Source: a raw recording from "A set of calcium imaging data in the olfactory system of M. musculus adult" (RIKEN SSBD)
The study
In vivo two-photon calcium imaging of the adult mouse olfactory system, from sensory neurons to mitral/tufted (M/T) cells, comparing activity during nasal airflow and during odors at several dilutions.

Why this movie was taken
It is one trial of a concentration series that includes guaiacol and acetophenone mixtures and blanks. The mouse is tracheotomized, with artificial sniffing, one cycle per 0.6 s (inferred). Odor: mixture containing guaiacol, 1:8100 (from the file label; proportions unknown). GCaMP3, brighter when calcium rises, is in M/T cells, probably dendrites in glomeruli (inferred); genotype not given. Both panels show the same 509 x 24 µm strip, 0.66 µm per pixel before 3x enlargement. Top: fluorescence in gray, lightly smoothed. Bottom: dF/F against the 48-53 s mean, 4 µm blur: black no change, red +30%, yellow +80%, white +150% or more, blue -25%, cyan -50%. 207 frames, 0.106 s apart, each the mean of 3 scans, cover 48.0-69.8 s of a 73 s recording. Stimulus times are not recorded; onset at about 55 s is inferred from other trials, offset unknown. No breathing trace. No motion or bleaching correction, so tissue movement can mimic signal changes.

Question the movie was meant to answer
Does M/T cell calcium change around the presumed odor time at this dilution, and if so where along the strip, in which direction and with what timing?

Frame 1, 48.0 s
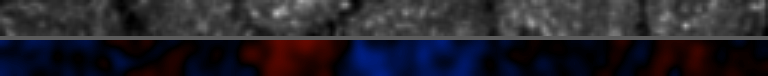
Mitral and tufted cells, the output neurons of the olfactory bulb, carry GCaMP3 here, and the signal probably comes from their dendritic tufts. The strip cuts through several finely mottled territories roughly 65 to 100 µm wide, separated by narrow dim gaps. That is about the size of mouse glomeruli, so the gaps are probably periglomerular cell bodies or vessels, which would lack the sensor.

In the bulb generally, each glomerulus pools axons from sensory neurons expressing one odorant receptor. These axons release glutamate onto the tufts, while periglomerular and other local interneurons inhibit them. Calcium in a tuft can therefore rise with excitation or fall below its resting level when ongoing activity is suppressed. Airflow alone can also drive some sensory neurons, so artificial sniffing may set a rhythmic baseline onto which the dilute guaiacol mixture is added.

The presumed odor is still about 7 s away, yet the tufts are not uniform: one territory sits about 8% above its own pre-odor mean, while the neighbor across a dim gap sits about 7% below. These are small departures, though the true fractional changes are larger because detector offset stays in the baseline. Because they follow glomerulus-like borders, they probably reflect spontaneous or sniff-locked activity at different phases, though a small tissue shift could contribute. One frame cannot tell which.

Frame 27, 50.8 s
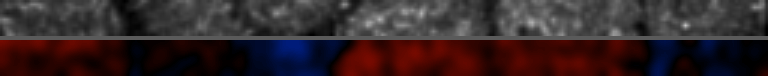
The glomeruli keep swinging above and below their own means before the presumed odor, which fits the earlier idea of sniff-locked activity at different phases. The central glomerulus goes from about 7% below its mean to about 12% above within half a second, and then cycles between roughly 10% below and 10% above every 0.6 s, the pace of the artificial sniff. The small neighbor across the dim gap does the opposite, about half a cycle later. The far-left territory keeps step with the central one, and the one beyond the central glomerulus follows slightly later, by just under 0.1 s, so their timing differs.

In other bulb recordings, airflow drives the axons of sensory neurons in about half of the glomeruli [PMC13116878], and local inhibition shifts M/T phase between glomeruli. That could explain this opposition, since all territories share one period but not one phase. Breathing-driven tissue shifts could still contribute. Any odor response must stand out against this baseline.

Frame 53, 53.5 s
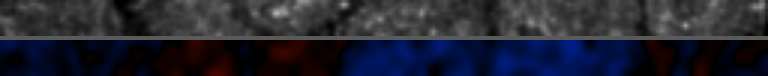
The mitral/tufted tufts are still in their pre-odor rhythm, and its timing matches the 0.6 s artificial sniff. The central glomerulus and the one beyond it are raised at 50.8 s, low at 51.7 s, raised again at 52.6 s and low at 53.5 s, and every intervening sniff brings its own rise and fall, so no slower rhythm is needed. The swings are modest, about 10% either side of the mean.

The small glomerulus next to the central one runs in antiphase, low when they are high. At 52.1 s the central tufts are low while those beyond are nearer their mean, so even this pair differs slightly in timing. The far-left glomerulus rises about 6% at 50.7 s but hardly at all at 52.5 s, so its drive or inhibition probably varies between sniffs. The tufts between the far-left gap and the small glomerulus stay almost flat, within about 3%: either airflow barely drives them in this trial or inputs at different phases cancel.

The dim gaps and bright spots hold position to within about 0.1 µm, which weakens a sideways-motion explanation; focus shifts remain possible.

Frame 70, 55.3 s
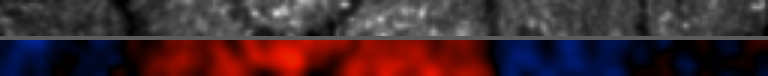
A group of adjacent mitral/tufted tufts breaks its sniff pattern at 55.3 s, close to the presumed odor onset. Until 55.2 s the central glomerulus and the small one beside it alternate, each reversing about every 0.3 s, as before. Then both are high together, along with the tufts between the small glomerulus and the far-left gap. The small glomerulus averages a little over 20%, near its usual high phase but about three times its usual peak. The central one is up about 19%, already above its earlier peaks of about 12%, at a moment when its rhythm predicts a value below the mean. The normally flat tufts near the far-left gap rise about 14%.

Guaiacol-mixture input is probably now driving these tufts through their sensory axons, overriding the airflow-set phase. The far-left glomerulus and the one beyond the central fall as their rhythm predicts, so nothing yet suggests odor-evoked inhibition there. The borders hold, making a strip-wide focus shift less likely, but this is one time point and an irregular sniff remains possible until the rise repeats.

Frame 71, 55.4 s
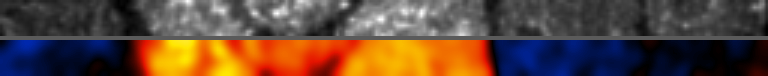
The mitral/tufted tufts now mount a response well beyond their sniff rhythm, so guaiacol-mixture input is probably driving them. In about 0.1 s, the tufts between the far-left gap and the small glomerulus climb from about 14% to about 65% above baseline, and the central glomerulus from about 19% to about 60%. Earlier sniff peaks stayed near 12%, which makes an irregular airflow-only sniff unlikely; in a blank trial of the same strip these two territories also rise about now, but only to about 20-25%, so a change in airflow or air source may add a little. The small glomerulus, strongest a moment ago, gains least, reaching about 40%, so order of onset does not predict strength here. Its sensory input may be weaker, or local inhibition may already be limiting it.

The rise stops abruptly at the dim gaps, and the same bright spots intensify in place, as expected if sensory axons with different receptors excite separate glomeruli; tissue movement would not readily respect these borders. The far-left glomerulus and the one beyond the central are about 6-9% low. That still nearly fits their rhythm's trough, so lateral inhibition is possible but unproven until their next expected peak.

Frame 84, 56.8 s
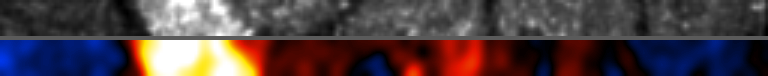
The mitral/tufted tufts now split into different response patterns, although they rose together. The tufts between the far-left gap and the small glomerulus peak near 120% at 55.6 s, fall to about 50% by 56.0 s, then climb back and exceed 150% in places by 56.8 s. That dip and stronger return suggest odor drive renewed by sniffs. The central glomerulus instead peaks near 110% at 55.7-55.8 s and decays to about 12% by 56.8 s, with one spot and the far rim lagging, probably because feedback inhibition, sensory adaptation or a fall in glutamate release ends its firing; GCaMP3's slow decay would blur when. The small glomerulus drops from about 40% but keeps making sniff peaks of about 24%, three times its pre-odor size, so weak odor drive probably continues there.

The far-left glomerulus sinks from 55.5 s to about 10% low and stays there for over two sniffs, missing its expected peaks. This strengthens the case for suppression, through lateral inhibition or lost sensory drive. The glomerulus beyond the central one is also held 7-14% low, but recovers to around baseline at 56.8 s, as the central response fades. The outermost territory slips to about 8% low more slowly.

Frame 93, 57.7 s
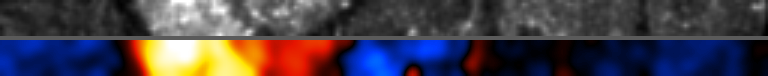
The mitral/tufted tufts settle into a sustained split: one group stays excited, the central glomerulus turns suppressed, and others follow the sniff. The strong tufts beside the far-left gap average about 140% at 56.9 and 57.5 s, exceeding 150% in places, with shallower dips at 57.2 and 57.8 s. This 0.6 s repeat supports drive renewed each sniff, riding on calcium that GCaMP3 clears slowly.

The small glomerulus jumps to about 26-28% at 57.1 and 57.7 s, decaying in between. These peaks keep the sniff period but come about 0.15 s later in the cycle than before the odor, so odor input has probably joined the airflow drive and shifted when these tufts fire.

The central glomerulus falls to about 15% below baseline, more in places, and misses its rhythmic highs. Feedback inhibition could outlast its excitation, or sensory drive could itself have fallen, as when suppressed M/T calcium was paired with suppressed glutamate input in other recordings [PMC8059884]. A bright spot and one rim stay raised, so its dendrites may not all be suppressed alike.

The glomerulus beyond regains modest swings while the far-left one and the outermost territory stay about 10% low. Yet the small glomerulus, beside the strongest tufts, escapes, so any lateral inhibition is selective rather than distance-graded.

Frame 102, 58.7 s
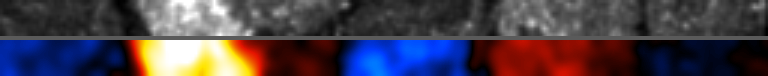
The mitral/tufted tufts hold their odor-period split while the rhythmic glomeruli take turns within each sniff. The small glomerulus jumps to about 30% at 58.4 s, 0.6 s after its last peak, and falls to about 5% between. That exceeds its usual pre-odor peaks of about 8%, so weak odor drive probably adds to the airflow rhythm. The glomerulus beyond the central one instead rises to about 15% at 58.0 s and again at 58.7 s. It has regained roughly its pre-odor swing around a slightly raised mean, so its earlier suppression was transient. The strongest tufts also peak at 58.1-58.2 and 58.7 s, dipping as the small glomerulus peaks, so these neighbors receive excitation or inhibition at different sniff phases.

The central glomerulus stays about 20-22% low with almost no rhythm, and its raised spot fades. Calcium decay next door shows the sensor can follow sniffs, so sustained inhibition or lost sensory drive explains this flatness better than sensor lag. The far-left glomerulus also stays about 10% low and flat.

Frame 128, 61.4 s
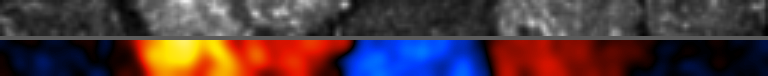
The mitral/tufted tufts keep their odor-period split, but the balance drifts. The small glomerulus peaks every 0.6 s, and its highs grow from about 30% to 35-40% by 59.5-60.8 s, so its rhythm persists and strengthens. At matched phases, the strongest tufts decline, from about 130% at 58.7 s to 110% at 60.5 s, with dips deepening to about 70% by 61.4 s. Sensory adaptation or growing inhibition could cause this; bleaching is a poor explanation because other territories rise meanwhile.

The glomerulus beyond the central one gains about 13% between 58.7 and 60.5 s and peaks near 30% at 60.5-61.1 s, three times its usual pre-odor peaks. It has therefore gone beyond recovery, perhaps through rebound from its earlier suppression or slow weak odor drive.

The central glomerulus stays about 25% low without clear rhythm, and its once-raised rim is now suppressed too. The far-left glomerulus nears baseline at 61.4 s, when the same phase at 59.6 s was still low. Its suppression may be lifting, but one frame cannot establish that. The outermost territory drifts back to about its mean. Nothing yet marks odor offset.

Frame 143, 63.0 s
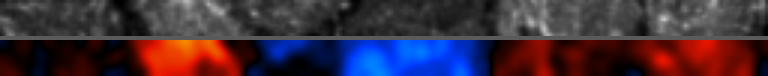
The mitral/tufted tufts now appear to lose their odor drive, with odor offset probably near 61.5-62.0 s; in a blank trial of the same strip the central glomerulus makes a small second bump around then, as if the air source switched. The strongest tufts peak only near 90% at 61.7 s, then 53% at 62.4 s and 37% at 62.9 s, so sniff-paced rebounds continue on a quickly falling mean as sensory input ends and GCaMP3 calcium clears. Slow adaptation alone would not easily explain so abrupt a change.

The small glomerulus misses its expected high at 61.9-62.0 s and stays 11-16% below baseline for about a second, perhaps because inhibition outlasts its weak drive. Airflow has not stopped: the glomerulus beyond the central one peaks at 61.6, 62.2 and 62.8 s, reaching about 40% before weakening.

The far-left glomerulus rises about 10-13% above baseline at 62.1 and 62.7 s, confirming that its suppression has lifted, through waning inhibition or returning sensory drive. The outermost territory, past the next dim gap, rises from 61.6 s and then swings between about 10 and 25% up, possibly a rebound. The central glomerulus remains about 25% low, so its suppression outlasts the presumed odor.

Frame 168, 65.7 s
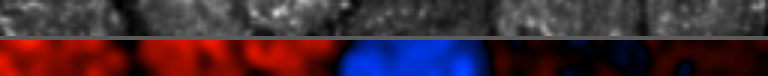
The mitral/tufted tufts are returning to airflow-driven rhythm, but the central glomerulus stays suppressed long after the presumed odor. The small glomerulus escapes its post-odor low with a first peak of about 10% at 63.2 s, then reaches about 24% at 63.7 s and 27% at 64.3 s, falling to about 8% at 65.2 s. At matched sniff phase it goes from about 7% below baseline at 63.0 s to 18% above at 64.8 s, so inhibition there has probably lifted, unmasking airflow drive.

The formerly strongest tufts have stopped falling and now swing each sniff between about 20% and 35%. They were almost flat before the odor, so sniff input, perhaps with lingering odor or raised excitability, now drives them. The far-left glomerulus alternates with them, peaking near 17-19% each sniff, as at 63.9 and 65.7 s.

The outermost territory is at 5-8% at 65.7 s but was 14% at 65.3 s, so it too is swinging, on a slowly falling mean as a transient rebound would. The central glomerulus remains about 25% low, but from 65.0 s a faint ripple appears, lifting it to about 20% low at 65.6-65.7 s; inhibition or depressed sensory input probably persists locally, since airflow clearly continues elsewhere.

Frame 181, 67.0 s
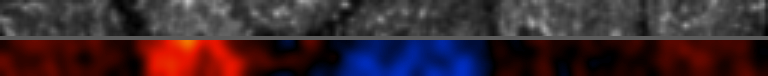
The central mitral/tufted tufts are escaping their long suppression in steps, one sniff at a time, some 4-5 s after the probable odor offset. Between sniffs they remain 20-23% low, but the faint peak at 65.6 s grows to about 14% low at 66.3 s and 7% low at 66.8 s, with spots near baseline, before falling back to about 12% low by 67.0 s. Peaks at the 0.6 s pace that grow each time suggest that sniffs again evoke calcium transients, probably as local inhibition wanes or sensory input recovers. The far-left glomerulus peaks at the same moments, as it did before the odor, whereas the outermost territory falls, which argues against a strip-wide focus shift.

Elsewhere the sniff rhythm persists. The small glomerulus alternates between about 25% and 2-8% above baseline, and the one beyond the central swings weakly in a different phase. The formerly strongest tufts still reach about 35%, so residual odor or increased excitability may amplify their airflow drive. The outermost territory returns to about 17% at 65.9 s, so its low value at 65.7 s was a sniff trough.

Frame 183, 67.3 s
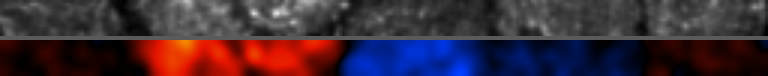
The mitral/tufted tufts pass through another airflow cycle, with the small glomerulus firing as most of its neighbors relax. It climbs from about 2% to 11%, then to 24% above baseline by 67.3 s, and its bright spots intensify in place. This upstroke suggests a fresh sniff-evoked burst of input. The glomerulus beyond the central one falls from about 2% above baseline to 6% low, and the far-left and outermost territories also decline, so each keeps its own phase, which argues against a strip-wide focus shift.

The central glomerulus sinks back to about 17% low between its own sniff peaks. This low is shallower than the 21-23% reached between earlier sniffs, so its mean is rising along with its peaks, as expected if weak sniff drive is returning on a depressed but recovering level.

The formerly strongest tufts rise from about 28% to 37% and ease to 32%, still following the sniff on a raised mean; lingering odor, slow clearance or raised excitability could explain the elevation.

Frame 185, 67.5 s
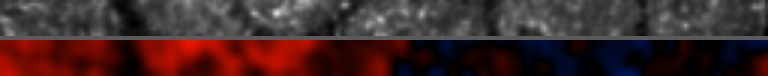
The central mitral/tufted tufts fire another, larger sniff-evoked calcium transient, continuing the growing series that marks returning airflow drive. They climb from about 17% low to around baseline in about 0.2 s, most steeply in the first 0.1 s. This comes about 0.6 s, one sniff, after the rise at 66.8 s, which stopped about 7% short of baseline. Inhibition is probably waning or sensory drive recovering, although these tufts have not regained their pre-odor peaks of about 10-12%.

Recovery is uneven within this glomerulus: the side facing the small glomerulus reaches about 10% above baseline and its bright spots intensify in place, while the far side only nears baseline. Individual dendrites may therefore differ in their input or inhibition.

The far-left glomerulus again rises in step, to about 14%, as the formerly strongest tufts relax. The small glomerulus is also past its peak and falling, but the two peaks are now only about 0.15-0.2 s apart rather than the 0.3 s of true pre-odor opposition, because the small glomerulus fires later in the sniff than it did before the odor. These different directions argue against a strip-wide focus shift.

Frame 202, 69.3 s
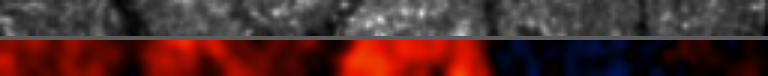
The central mitral/tufted tufts regain their sniff rhythm and overshoot it as the long suppression lifts. Successive peaks at 67.5, 68.1, 68.6 and 69.3 s climb from around baseline through about 10% and 19% to 27%, more than double the pre-odor 10-12%, while the lows between rise from about 13% below baseline at 67.8 s to about 3% below at 69.0 s. Lows and highs rising together suggest that inhibition is waning or sensory drive is recovering; the overshoot may be rebound excitability.

The small glomerulus weakens meanwhile, its sniff peaks falling from about 24% to 16% while its lows sink to baseline, though its rhythm stays clear. Returning central activity may inhibit it, though the trend alone cannot show that.

The far-left glomerulus keeps step with the central one, reaching about 14-17%, while the formerly strongest tufts and the outermost territory peak as the central one falls or bottoms out. Those strongest tufts swing between roughly 17-20% and 33-37%. The glomerulus beyond the central one swings between about 10% low and its baseline, so recovery differs between glomeruli.

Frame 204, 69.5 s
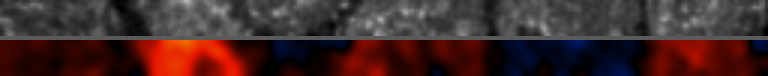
The mitral/tufted tufts hand activity across the strip within one sniff: the central and far-left glomeruli relax together as the formerly strongest tufts and the outermost territory are driven. The central glomerulus drops from about 27% to 8% above its pre-odor mean in 0.2 s, so the overshoot is a brief sniff-evoked transient that GCaMP3 can follow down. The outermost tufts climb steadily to about 13%, whereas the strongest ones barely change at first, then jump from about 20% to 30% in the last 0.1 s. Airflow drive, or release from inhibition, probably reaches them at a slightly later phase.

The small glomerulus falls with the central one, from about 7% to just below its mean. It had peaked shortly before the central one, so both are now on the falling side of the cycle, offset rather than opposed. This gives little support to direct suppression of one by the other. The glomerulus beyond the central one flickers to its baseline and returns to about 3% low, so it remains weakly driven.

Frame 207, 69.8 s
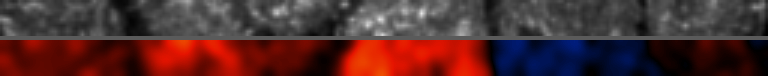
The mitral/tufted tufts complete another airflow cycle, each glomerulus taking its turn, and the central one fires again. The formerly strongest tufts peak near 36% at 69.6 s, the small glomerulus reaches about 13% by 69.7 s, and the central glomerulus then jumps from about 7% to 29% within 0.1 s, its bright spots intensifying in place. This comes roughly one sniff after its 69.3 s peak. So steep an upstroke suggests a synchronous burst of sensory input, or sudden release from inhibition.

The central low is now just above baseline, compared with about 3% below at 69.0 s, so recovery continues, while the peak roughly matches the last one. The overshoot may be leveling off, although this peak may be cut short as the movie ends.

The small glomerulus again rises as the central one bottoms out and peaks just before it fires, the same offset as in the last cycle. The glomerulus beyond stays about 6-9% low, with a weak sniff rhythm close to its pre-odor size around a slightly lowered mean, nearly 8 s after the probable odor offset.

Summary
Mitral and tufted cells collect sensory input in glomeruli, where local inhibition shapes their firing. Here, GCaMP3 in what are probably their dendritic tufts shows glomerulus-sized territories, each with its own rhythm. From 48 to 55 s most swing about 5-12% around their means at the 0.6 s artificial sniff, some in antiphase, while the territory that later responds most is nearly flat. At 55.3-55.4 s three adjacent territories rise together, then diverge. The strongest exceeds 150% in places by 56.8 s, stays high with sniff-paced dips, and weakens until its last large peak, about 90%, at 61.7 s. The small glomerulus keeps sniff swings of up to 30-40%, several times its pre-odor size, until 61.4 s. The central one peaks near 110% at 55.7-55.8 s, then falls to about 25% below its mean and stays flat until about 65 s, through inhibition or lost sensory drive. The far-left glomerulus is held about 10% low until about 61.5-62 s; the beyond-central one is low for about 1.5 s and later rises to 40%. After 62 s the strong response falls to a rhythm of 17-37%. Central sniff peaks return faintly from 65.0 s, grow with each sniff, and reach 27-29% by 69.3-69.8 s.

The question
Yes for this trial, with limits. Calcium clearly changes near the presumed onset: 55.3-55.4 s shows three adjacent territories rising beyond any earlier sniff peak, with sharp borders at the dim gaps. Direction and timing depend on the glomerulus: sustained excitation (56.8-61.7 s), brief excitation then prolonged suppression (central; 55.8 versus 61.4 s), or early suppression (far-left, until about 61.5-62 s; beyond-central, raised by 60.5 s). A blank trial of the same strip shows only weak rises from about 55.5 s, to about 33% in the central and 27% in the strongest territory, a second central bump of about 20% at 62 s, and none of the sustained suppression. So most of the response needs odor, but a small part could be an airflow or switching effect, and the bump supports an offset near 61.5-62 s. Strength does not simply fall with dilution: the strongest territory exceeds its peaks of about 70% at 1:100 and 1:300, whereas the beyond-central one is weaker here than at either. Opposite changes in neighbors and bright spots fixed to about 0.1 µm make sideways motion an unlikely cause. Stimulus times are unrecorded, and a single trial cannot say which mixture component acts.

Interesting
1. The central glomerulus switches from excitation to suppression that outlasts the probable odor by 3-5 s, while its neighbor stays excited. The same sequence appears in the 1:100, 1:300 and acetophenone-mixture trials, where the later suppression is shallower, but not in the blank. Local inhibition or depressed sensory input could cause this; in other recordings suppressed M/T calcium usually came with suppressed glutamate input [PMC8059884], which favors the second. I am confident of the sequence, not the mechanism; imaging glutamate or sensory axons alongside the tufts, or blocking GABA receptors locally, would test it.

2. The small glomerulus fires about 0.2 s later in the sniff during the odor and about 0.15-0.2 s later afterwards, so its pre-odor opposition to the central one becomes a shorter offset. The odor-period delay appears in the other three odor trials but not in the blank. Odor input added to airflow drive, or changed inhibition, could set this delay. I am fairly confident of the shift; recording airflow and varying sniff rate over many trials would test its cause.

3. After the probable offset, the central glomerulus peaks at more than twice its pre-odor range, and the formerly strongest tufts, almost flat before the odor, still swing up to 36% at 69.6 s. The central overshoot also follows the 1:100 and 1:300 trials but not the blank, so baseline drift is an unlikely cause there. The raised strongest tufts are peculiar to this trial among those compared. Rebound excitability or lingering odor could explain either. Confidence in the mechanism is low; longer recordings and measured odor clearance would separate them.

